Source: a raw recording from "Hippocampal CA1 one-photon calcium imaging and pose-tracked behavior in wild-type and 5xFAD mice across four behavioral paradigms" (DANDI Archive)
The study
A collection of 201 sessions from 47 wild-type and 5xFAD mice in three open-field paradigms and a contextual fear task, made for asking how CA1 cells represent place, movement, objects and context across days, genotypes and treatments.

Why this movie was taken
One routine session, not chosen for its content. A wild-type male (H09, 6 months, no drug stated) explores a 44 x 44 cm arena with four fixed objects, day 2 of 4. Dorsal CA1 is filmed through a GRIN lens; GCaMP6s brightens as calcium rises in active neurons. Left: fluorescence, fixed contrast. Right: local dF/F above each pixel's 30th percentile, diffuse background subtracted, black 0 to white +11.5%; field-wide changes show only on the left. The animal is not shown. Clip 0-59.43 s, starting 369 s into the session; 10 frames averaged per frame (about 0.34 s), so fast events are blurred. Pixel 2.12 µm; motion-corrected by the authors; lossy compression leaves blocky texture. Scored: object 4 at 0.7-1.9 and 33.9-37.4 s; object 3 at 7.3-9.1, 38.2-40.9, 52.1-53.8 s; object 1 at 31.5-32.1 s; rearing 3.0-3.7, 16.7-18.1, 59.0-59.4 s. Mean speed per 2 s: 1-11 cm/s.

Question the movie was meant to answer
Which cells change in calcium, when and where in the field, and does any of this relate to position, speed, rearing or object visits?

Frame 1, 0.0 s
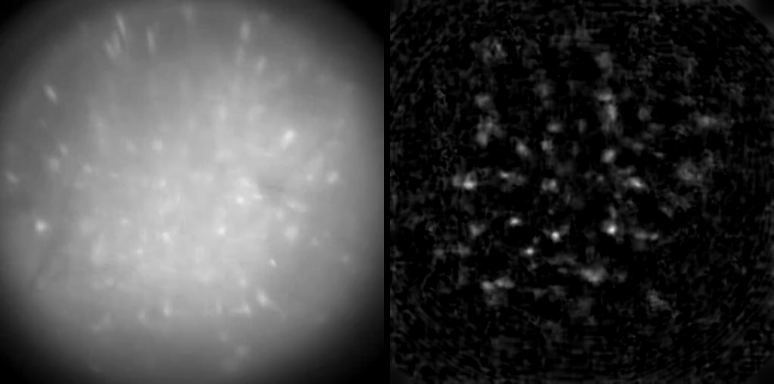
The CA1 network already has a sparse, scattered set of neurons with raised calcium as the clip opens. Pyramidal cells in dorsal CA1 receive input from CA3 and entorhinal cortex, and their spikes admit calcium, which GCaMP6s reports with a rise over a fraction of a second and a decay lasting a second or more. In other recordings, many of these cells fire in particular places, and some are modulated by speed, objects or rearing. This session asks whether such links appear while a wild-type mouse explores a familiar type of arena with four objects.

Several compact, soma-sized sources in the centre of the field stand clearly above their own baselines. Their active neighbours are interspersed with quiet tissue, so cells are being recruited individually rather than as one block. Broader, dimmer patches are probably defocused cells or overlapping neurites, since one-photon light collects from several depths. Some cells toward the field edge look bright in raw fluorescence yet barely register in dF/F, so their brightness reflects indicator level or resting calcium rather than a current transient.

The scored object 4 visit starts at 0.7 s. Because GCaMP6s decays slowly, some of this signal may be left from spikes before the clip, so it cannot yet be tied to that visit.

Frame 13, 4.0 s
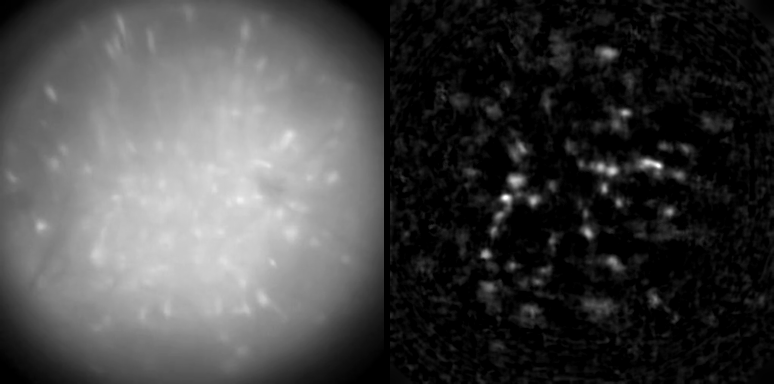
The active set of CA1 neurons turns over within a few seconds. Several cells bright at the start fade by 1.3-2.0 s, the pace expected as GCaMP6s decays after spiking stops. Others take over at 0.7 s, as the object 4 visit is scored: a cell above and left of centre, already partly raised, steps up together with two cells below centre. One of the lower two is fading by 2.0 s, while the other and the upper cell outlast the visit. They share an onset with contact but not a duration, and a single visit cannot show object coding.

The strongest transient is in an elongated source beside the dark, probably vascular, shadow. It appears by 2.7 s, before rearing is scored at 3.0 s, and persists to 4.0 s, suggesting sustained or repeated firing not started by the rear itself.

During the rear, a left-central group begins to brighten, and by 4.0 s it forms a curved string, with a second row toward the shadow. These may be neighbouring cells firing together or a beaded dendrite; tissue displacement during rearing could also contribute.

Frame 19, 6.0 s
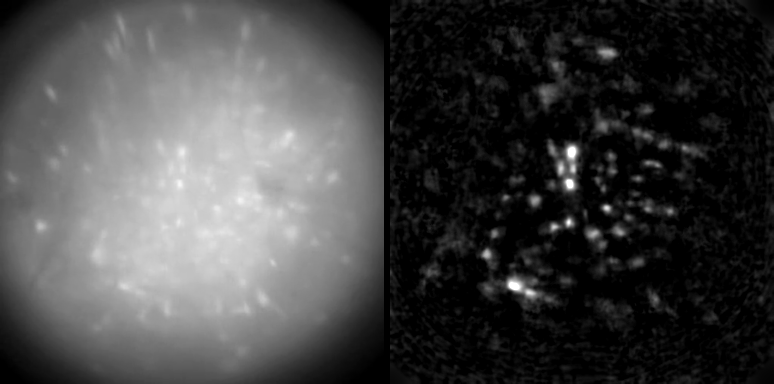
CA1 hands activity to a new set of neurons while no rear or object visit is scored. The curved string and the elongated source beside the shadow fade over about two seconds, consistent with calcium clearance and slow GCaMP6s decay after firing drops. The string outlasts the rear in place, which weakens tissue displacement as its cause. Its lower end fades last, favouring separate cells over one dendrite.

A cell just above centre brightens steeply by 4.7 s and stays bright, suggesting continued firing. Close neighbours below it join over the next second, and the lowest surges only between 5.7 and 6.0 s. These staggered onsets suggest individually recruited cells. A pair nearer the centre and a lower-left source with a tapering tail, perhaps a soma and its proximal dendrite, switch on by 5.0 s.

These onsets precede the object 3 visit at 7.3 s by over a second. Place-related firing along the path is plausible, but untestable without position.

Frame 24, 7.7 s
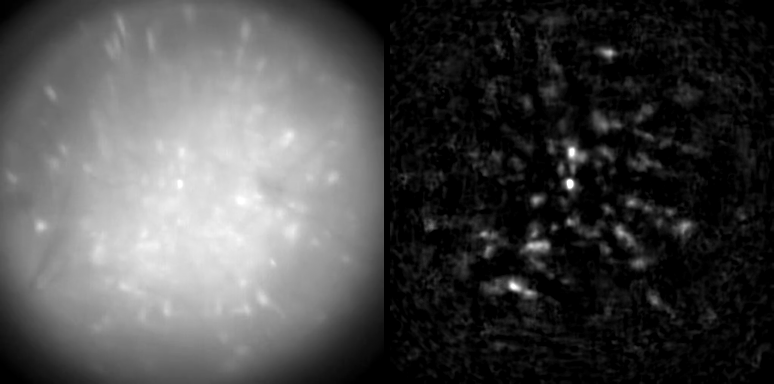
The CA1 cells recruited before the visit now separate by how long they stay active. In the cluster above centre, the upper and lowest cells remain well above baseline at 7.7 s, while the two between them fade from about 7.1 s. The lowest peaks around 6.4-6.7 s and has lost at least a quarter of its signal by 7.7 s; it exceeds the display's ceiling, so this decline hardly shows. That course fits a dense burst whose calcium is clearing, and does not require continued spiking. The pair nearer the centre and the lower-left source's tail also fade, consistent with calcium clearance after firing slows.

Below and left of centre, a faint arc emerges by 6.7 s, and its left part brightens into a compact bar by 7.4 s. Its onset precedes the object 3 visit at 7.3 s, so the visit did not start it, though approach to the object could matter.

Raw fluorescence meanwhile rises across the whole field, beginning before the visit and while the mouse averages 11 cm/s, one of its fastest stretches. Locomotion-linked calcium in neurites and out-of-focus cells could raise it, but blood flow or an optical change that accompanies movement could also do so.

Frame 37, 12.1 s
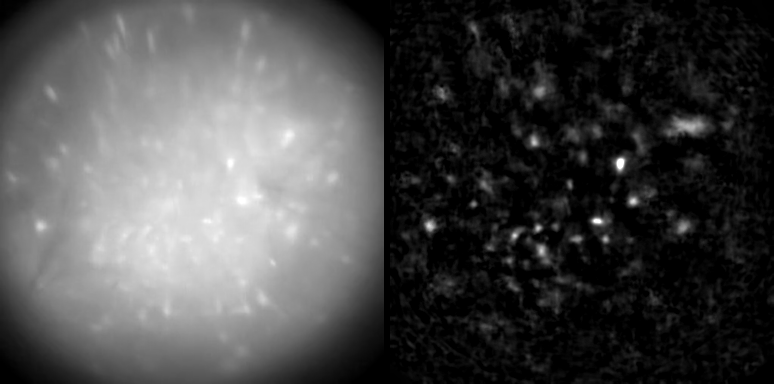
CA1 passes activity from the cluster above centre to other scattered neurons. The cluster's upper cell fades mostly by 10.7 s, while its lowest declines over about four seconds, first quickly and then more slowly, suggesting that weaker firing may follow its main burst. A compact cell beside the shadow brightens by 8.4 s, during the object 3 visit, peaks near 9.1 s as the visit ends, and is still clearly raised at 10.7 s. One coincidence, plus slow GCaMP6s decay, cannot separate object, place or chance.

Later recruits fire with no visit or rear scored. An upper-left source flares around 10 s and fades within about a second. A cell above the shadow appears by 11.4 s and intensifies by 12.1 s, as does one below centre. Small sources in the lower-left field brighten from about 10 s. A left-edge cell, already bright in raw fluorescence, now registers in dF/F, so it is probably active.

The lower-left source's "tail" becomes a separate lobe at 9.1 s, favouring a second cell over a dendrite. The broad raw rise outlasts the visit, peaking at 10.7 s, and has receded by just under half at 12.1 s, which leaves summed activity, blood flow and optical change all possible.

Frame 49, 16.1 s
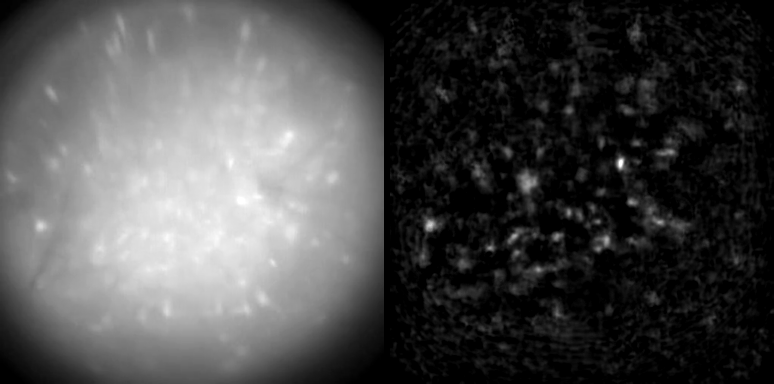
CA1 keeps one neuron strongly active while the neurons around it turn over. The cell above the shadow stays near its peak from about 12.1 to 13.8 s and then declines steadily, losing some 40% by 16.1 s, although it still exceeds the display's ceiling for much of this time. The plateau of nearly two seconds suggests repeated spiking; the later fall fits firing that stops or tapers while calcium clears. The left-edge cell also remains raised, while the cell below centre fades gradually from about 13 s, falling to half by about 15 s.

New recruitment is local and staggered. A lower-left string brightens by 12.8 s and weakens after 15.4 s. Several compact cells below centre join by 14.1 s. Right of the shadow, one elongated source fades as its neighbour rises. An oblique band follows below the shadow by 14.8 s; active cells or neurites could produce it, but vascular change might contribute.

No rear or visit is scored, so these onsets may reflect the route or internally generated activity. Raw fluorescence rises again across the whole field toward 16.1 s, before rearing at 16.7 s and with mean speed at 11 cm/s. With no visit this time, locomotion is a better candidate for that signal than object contact.

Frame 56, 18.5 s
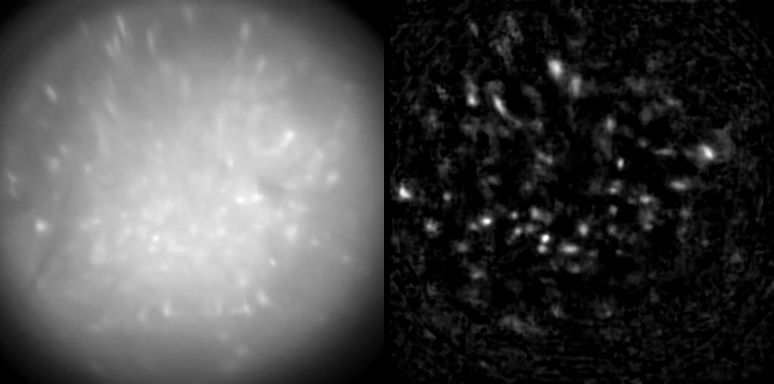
CA1 recruits neurons densely during this rear (16.7-18.1 s), but in stages. A cell above and left of centre brightens by 16.5 s, before the rear, peaks at 16.8 s and fades to about half by 18 s, consistent with a short burst followed by calcium clearance. Two compact cells below and left of centre switch on together at 16.8-17.1 s, just after rearing is scored, and stay bright. A source near the top climbs from about 17.1 s, a right-edge source follows by 17.8 s and, as the rear ends, a new left-edge cell. Onsets spread over more than a second argue against one rear-locked volley, although several fall within the rear; posture, place or internal sequences could all contribute. The cell above the shadow keeps declining, probably as its firing tapers.

A curved upper-left streak emerges abruptly by 18.1 s. It could be a dendrite or an off-axis cell, but rear-related tissue or vessel movement is also possible.

Raw fluorescence peaks around 16.8-17.5 s, then recedes while more discrete sources brighten, so summed activity of these resolved cells is a weaker explanation. As the rear ends, raw fluorescence drops by about 4% within one frame, by nearly the same fraction from centre to rim. Such an even, abrupt step suits an optical change better than calcium clearance alone.

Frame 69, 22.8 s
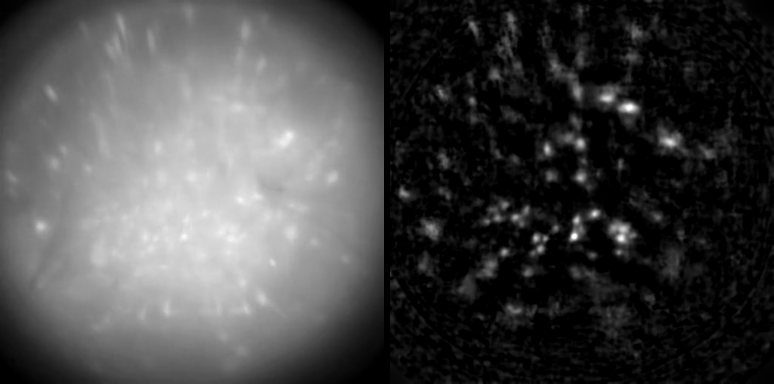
CA1 first hands activity over gradually, then recruits several separated cells almost together, with no rear or visit scored. The curved streak dims by 19.8 s, soon after the rear, so a brief transient and rear-related movement both remain possible. The top pair fades over about three seconds. Of the two compact cells below and left of centre, the left dims first, while the other stays bright to 20.8 s, suggesting longer firing.

A side-by-side pair above centre switches on by 19.1 s, and its right member fades sooner, which favours two cells. Below and right of centre, one cell brightens by 19.8 s and neighbours above it join by 20.8 s; by 22.8 s the first has dimmed while they strengthen.

Between 22.2 and 22.8 s, two upper-right cells, a source above the shadow and several near centre brighten. Shared input during a brief population event could explain this, as could converging place responses; a small focus shift might contribute.

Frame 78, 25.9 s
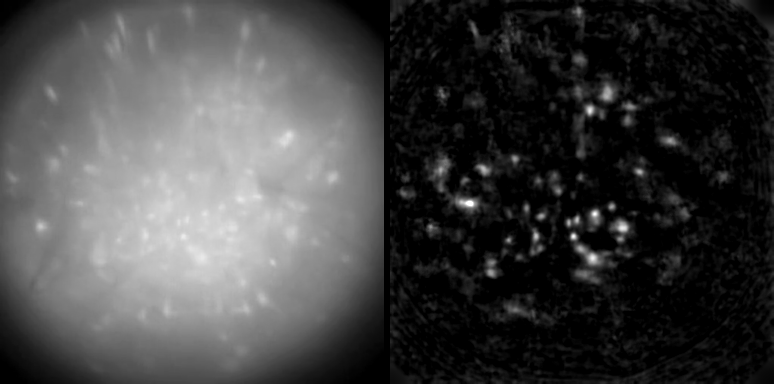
CA1 cells that brightened together near 22.8 s now fall silent at different times, so any shared input did not impose a common duration. The upper-right pair stays bright to 24.2 s. Its right member then dims, as does the source above the shadow, while the left signal becomes rounder by 24.8 s, perhaps because an overlapping cell joins. A new cell just below that one is bright from 24.8 s.

Elsewhere recruitment is again one cell at a time. A left-side cell appears at 24.2 s, brightens steeply by 24.8 s and holds to 25.9 s, suggesting continued firing. Two compact cells below centre, both bright by 23.2 s, decline at different rates: the left one has lost over a third by 25.9 s, while its neighbour is only slightly weaker, as expected if firing ends at different times. Cells farther right join by 25.5 s and one beneath them by 25.9 s. The beaded column above centre fades to a smooth streak, possibly a neurite, vessel edge or defocused cell.

Raw fluorescence peaks at 23.5 s, then recedes with no rear or visit scored, further weakening a link to either.

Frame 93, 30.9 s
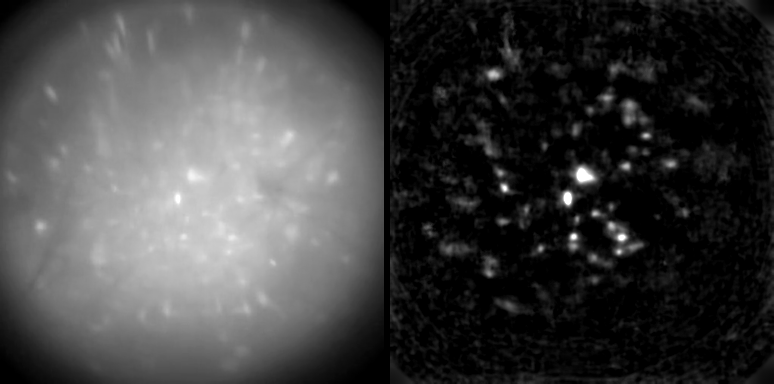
CA1 now concentrates much of its strongest activity in two neighbouring central neurons, recruited over two seconds apart. The first is silent at 27.5 s, bright by 28.2 s and strongest near 28.9-29.2 s. It still stands out even in raw fluorescence at 30.9 s, but by then it has lost about a third of its signal in a smooth decline hidden by the display's ceiling. A dense burst lasting roughly a second, followed by calcium clearance, is therefore enough to explain it, though tapering spikes cannot be excluded. Its neighbour is barely raised at 30.2 s, bright at 30.6 s and stronger by 30.9 s, probably with another dense burst; its left part leads the right, so its broad, angular outline could hide two overlapping cells. Both onsets precede the object 1 visit at 31.5 s, so contact did not start them, though approach or place might.

Around them, the left-side cell fades gradually from 26.9 s, consistent with tapering firing and calcium clearance. A compact cell between it and the centre switches on by 29.2 s, then weakens. In the ring below and right of centre, activity moves from the lowest member to cells on the right by 30.2 s, again cell by cell.

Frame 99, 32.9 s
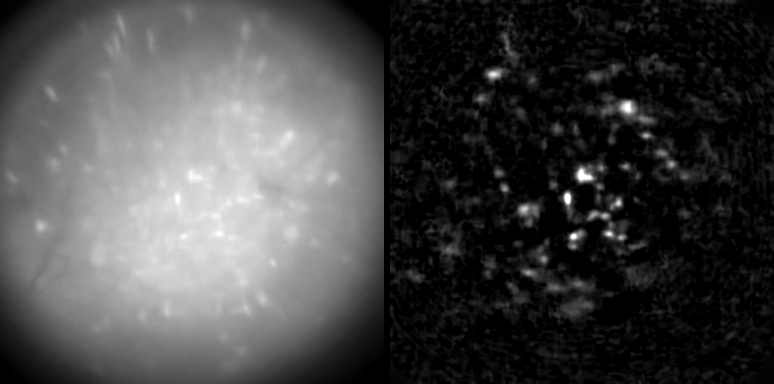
CA1's two dominant central neurons stay bright through the object 1 visit (31.5-32.1 s) without an obvious step at contact or departure. Both fired beforehand. The lower one has been declining smoothly since about 29.2 s and simply continues, so nothing shows that contact added spikes. The upper one holds near its peak until 31.6 s and has lost nearly half by 32.9 s, as expected when firing ends and calcium clears. As it dims its uneven, lobed outline emerges, giving modest support to overlapping cells. Place or approach could still drive them, but one visit cannot show it.

Lower-amplitude activity shifts around them. The ring's strongest right-hand cell weakens from 31.6 s, while small sources above it strengthen by 32.2 s. A source left of centre appears during the visit, at 31.9 s, and grows through 32.9 s. An upper-right cell, weakly raised during the visit, surges only at 32.9 s, about 0.8 s after it, probably with a fresh burst.

Raw fluorescence begins a broad rise at about 31.6 s and is still climbing at 32.9 s. Diffuse lower patches appear alongside it, so neuropil, blood flow or optical change may contribute to them.

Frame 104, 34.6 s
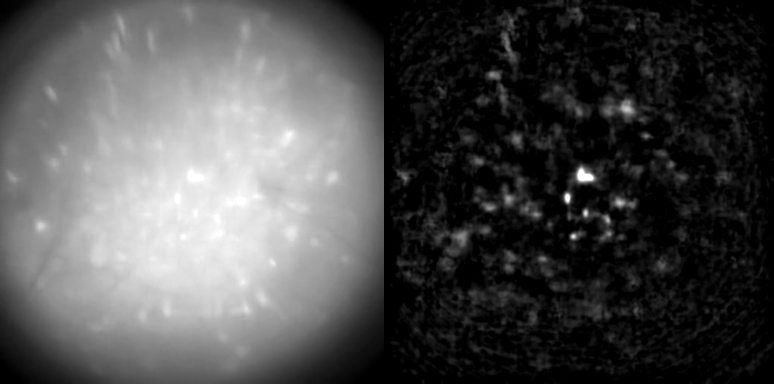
CA1 re-excites one of its two dominant central neurons instead of letting both run down. The upper source jumps between 33.2 and 33.6 s by at least 40% of the signal it had left, and then declines again by 34.6 s. Slow indicator decay cannot produce a second rise, so renewed spiking is likely, most simply as another short burst. This begins before the object 4 visit is scored at 33.9 s, so contact did not trigger it, though approach or place might. Its lobes brighten together, which fits one irregularly outlined cell or two co-active ones. The lower neuron receives no such boost and keeps fading, and a thin extension beneath it, perhaps a neurite, becomes clear by 33.2 s.

The upper-right cell dims from 33.6 s, and the source left of centre weakens after 33.9 s, as expected when calcium clears. An arc in the ring brightens at 33.2 s, then breaks up.

No volley marks the start of the visit. Raw fluorescence climbs from before it to 34.6 s, while the mouse averages 9 cm/s, and broad, weak dF/F patches spread, probably from neuropil, blood flow or optical change rather than new cells.

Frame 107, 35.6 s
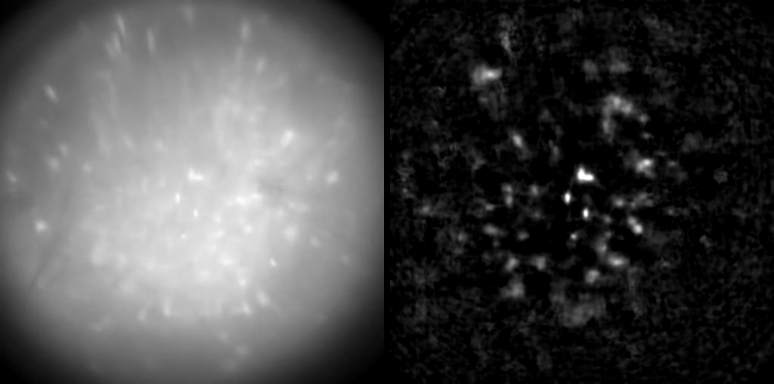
CA1 recruits a scattered set of neurons about one to two seconds into the object 4 visit, while the signals of its dominant central cells run down. Within the ring, the upper cell brightens by 34.9 s and holds, suggesting renewed spiking, while the right-hand arc and lowest member fade. The dominant upper source is still bright at 35.6 s but lower than at its 33.6 s rebound, so its latest burst has probably ended.

Farther out, a cell above and left of centre peaks near 35.3 s and then softens. An upper-left source rises by 35.3 s and persists. A source above the shadow and a pair right of the ring strengthen through 35.6 s, when cells just below the ring join. These staggered onsets do not form one contact-locked volley. Object or place input could contribute, but the similar recruitment near 22.8 s needed no visit.

Raw fluorescence drops by about 4.5% between 34.6 and 34.9 s, by nearly the same fraction from centre to rim, and then recedes more slowly as these sources emerge, much as at the end of the second rear. A step this even suits an optical change, which could favour different cells, including the upper-right patch that becomes hooked, although the single-cell rises and falls still suggest real calcium transients.

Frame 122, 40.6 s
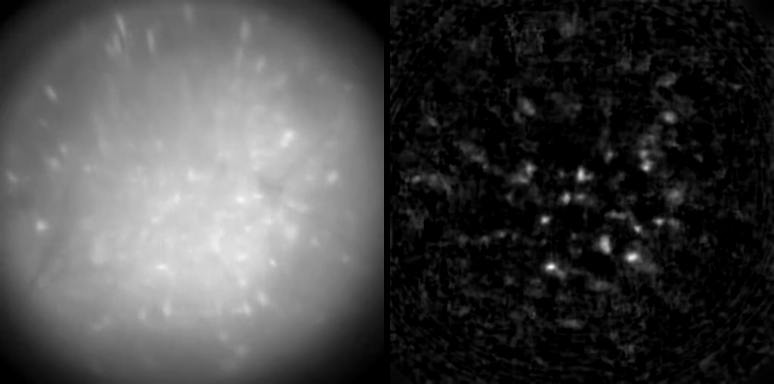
CA1 lets its dominant central cells run down while activity moves to other neurons across the end of one object visit and much of the next. The upper dominant source weakens from 36.3 to 39.6 s. At 40.0 s, during the object 3 visit, its left lobe brightens again two- to threefold while the right lobe rises much less. That renewed firing on one side further supports two overlapping cells.

Left of centre, a close pair appears together by 36.3 s, late in the object 4 visit, and peaks near 36.9 s. It separates into two points by 38.3 s and fades over about three seconds, consistent with firing that tapers as calcium clears. The hooked upper-right patch gives way to a compact source by 37.3 s. A spot below it peaks at 38.9 s, too late for one dendritic spike, so separate cells are likelier.

Below and right of centre, a source strengthens by 38.3 s, around object 3 contact, and weakens by 40.6 s. Two lower cells join by 39.6 and 40.0 s. Their staggered onsets during the visit allow object or place input, but show no contact-locked volley.

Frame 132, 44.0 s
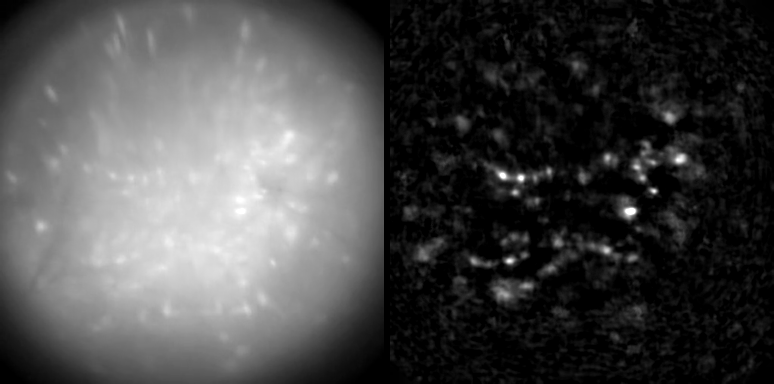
CA1 replaces much of its active set around and after the end of the object 3 visit at 40.9 s, with no new visit or rear scored. A source in the upper-right cluster begins to rise at 40.6 s, as the visit ends, flares by 41.3 s and then fades slowly, reaching half only near 43.6 s, as calcium clears after a burst. The cells recruited late in the visit fade at different times: the lowest is lost after about 43 s, while one in the ring stays raised longer, so departure does not silence them together.

Between 41.6 and 42.3 s, a cell left of the shadow switches on, climbs until about 43.3 s and stays bright to 44.0 s, also in raw fluorescence, suggesting repeated spiking. A small source nearer the shadow appears with it, and a cell above and right follows by 43.0 s. Left of centre, a streak resolves into two bright points by 44.0 s, favouring neighbouring cells over one neurite; a lower oblique band remains ambiguous.

Raw fluorescence dips after about 42.3 s and is rising again by 44.0 s while these sources stay sharp, so they do not simply follow it. Place-related or internal recruitment remains possible.

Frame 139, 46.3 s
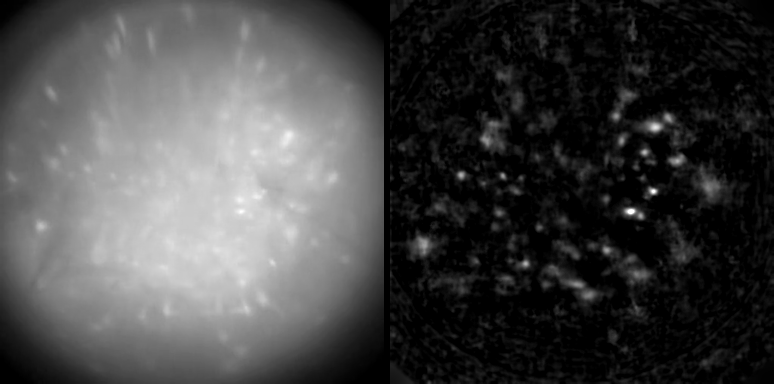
CA1 keeps one neuron active while most cells that joined with it or shortly after fall away, with no visit or rear scored. The cell left of the shadow has now been bright for about four seconds. It loses about a third of its signal between 44.0 and 45.7 s and then levels off, so some firing probably continues rather than one burst simply decaying. The small source nearer the shadow, which appeared with it, strengthens again by 45.7 s, suggesting renewed spiking, and a neighbour touching the dominant cell joins by 46.0 s.

Left of centre, the paired cells fade over about two seconds from 44.3 s, as expected when firing stops and calcium clears. Weaker sources beneath them appear as separate points, further favouring a cluster of cells over one neurite. The lower-left row fades too. New recruitment shifts to an upper-right cell, faint before 46.0 s and strong by 46.3 s, and an oblique band below centre, perhaps overlapping cells or a neurite.

Raw fluorescence recedes after about 45 s as diffuse patches appear toward the edges, so blood flow or optical change may contribute to those.

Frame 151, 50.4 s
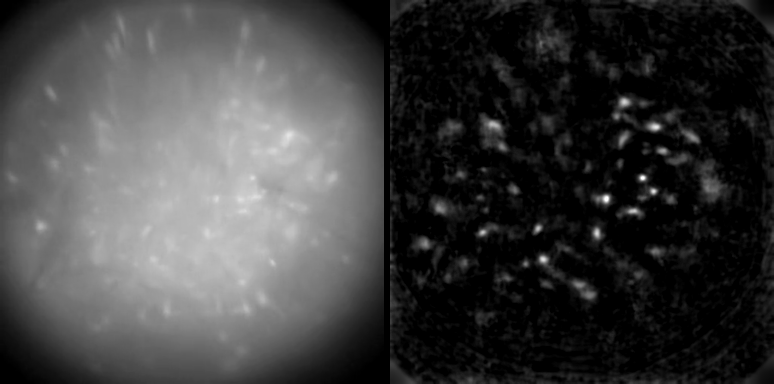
CA1 recruits a new set of neurons around the cell left of the shadow, which itself fires again before winding down, with no visit or rear scored. Between 46.3 and 47.0 s, a compact cell just left of it switches on, and an elongated source below and left of centre rises too. The dominant cell climbs over the same interval to a second peak near 47.3 s, at least as strong as its first in the raw signal, which slow decay cannot produce. A cell beneath the elongated source is faint at 46.7 s and bright by 47.3 s. Clustered onsets could reflect shared input or place responses that overlap along the route.

Their durations differ. The compact cell stays bright for over three seconds, suggesting repeated spiking, while a smaller source touching it flares near 48.3 s and fades, favouring a second cell. The upper-right cell also stays bright, for about four seconds. The two lower sources decline gradually after 48 s, as does the dominant cell, consistent with calcium clearance as firing slows. Nearer the shadow, another cell strengthens through 49.0 s and persists; one below the compact cell joins by 50.4 s, still before the object 3 visit at 52.1 s.

Raw fluorescence falls overall, apart from a brief field-wide bump at 48.0 s, so these local rises do not simply follow it.

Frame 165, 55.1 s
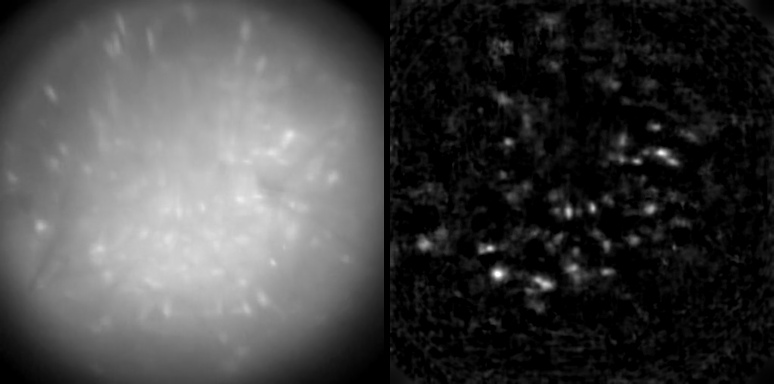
CA1 exchanges most of its active set around the object 3 visit (52.1-53.8 s), in steps rather than as one volley. The cells around and left of the shadow fade from 51.0 to 52.7 s, as firing slows and calcium clears. The upper-right cell recruited near 46 s brightens again at 50.7 s, suggesting renewed spiking, and then fades slowly through the visit. A cell below centre appears by 52.0 s, at the edge of contact, and two neighbours beside it join at 53.4 and 54.4 s.

During the visit, an elongated source below that upper-right cell surges by 52.7 s and stays bright to 55.1 s, suggesting repeated spiking. A lower-left bar strengthens and then weakens, while a compact cell beneath it climbs to a peak near 54.4-54.7 s, after the visit ends, and persists. Object or place input could contribute, but these outlasting responses are not specific to contact.

Raw fluorescence sits near its lowest through the visit and rises only afterwards, from 54.4 s, across the whole field as mean speed goes from 1 to 11 cm/s. The handover of cells is therefore already under way before that rise. Locomotion-linked neuropil activity, blood flow or optical change could produce the field-wide jump.

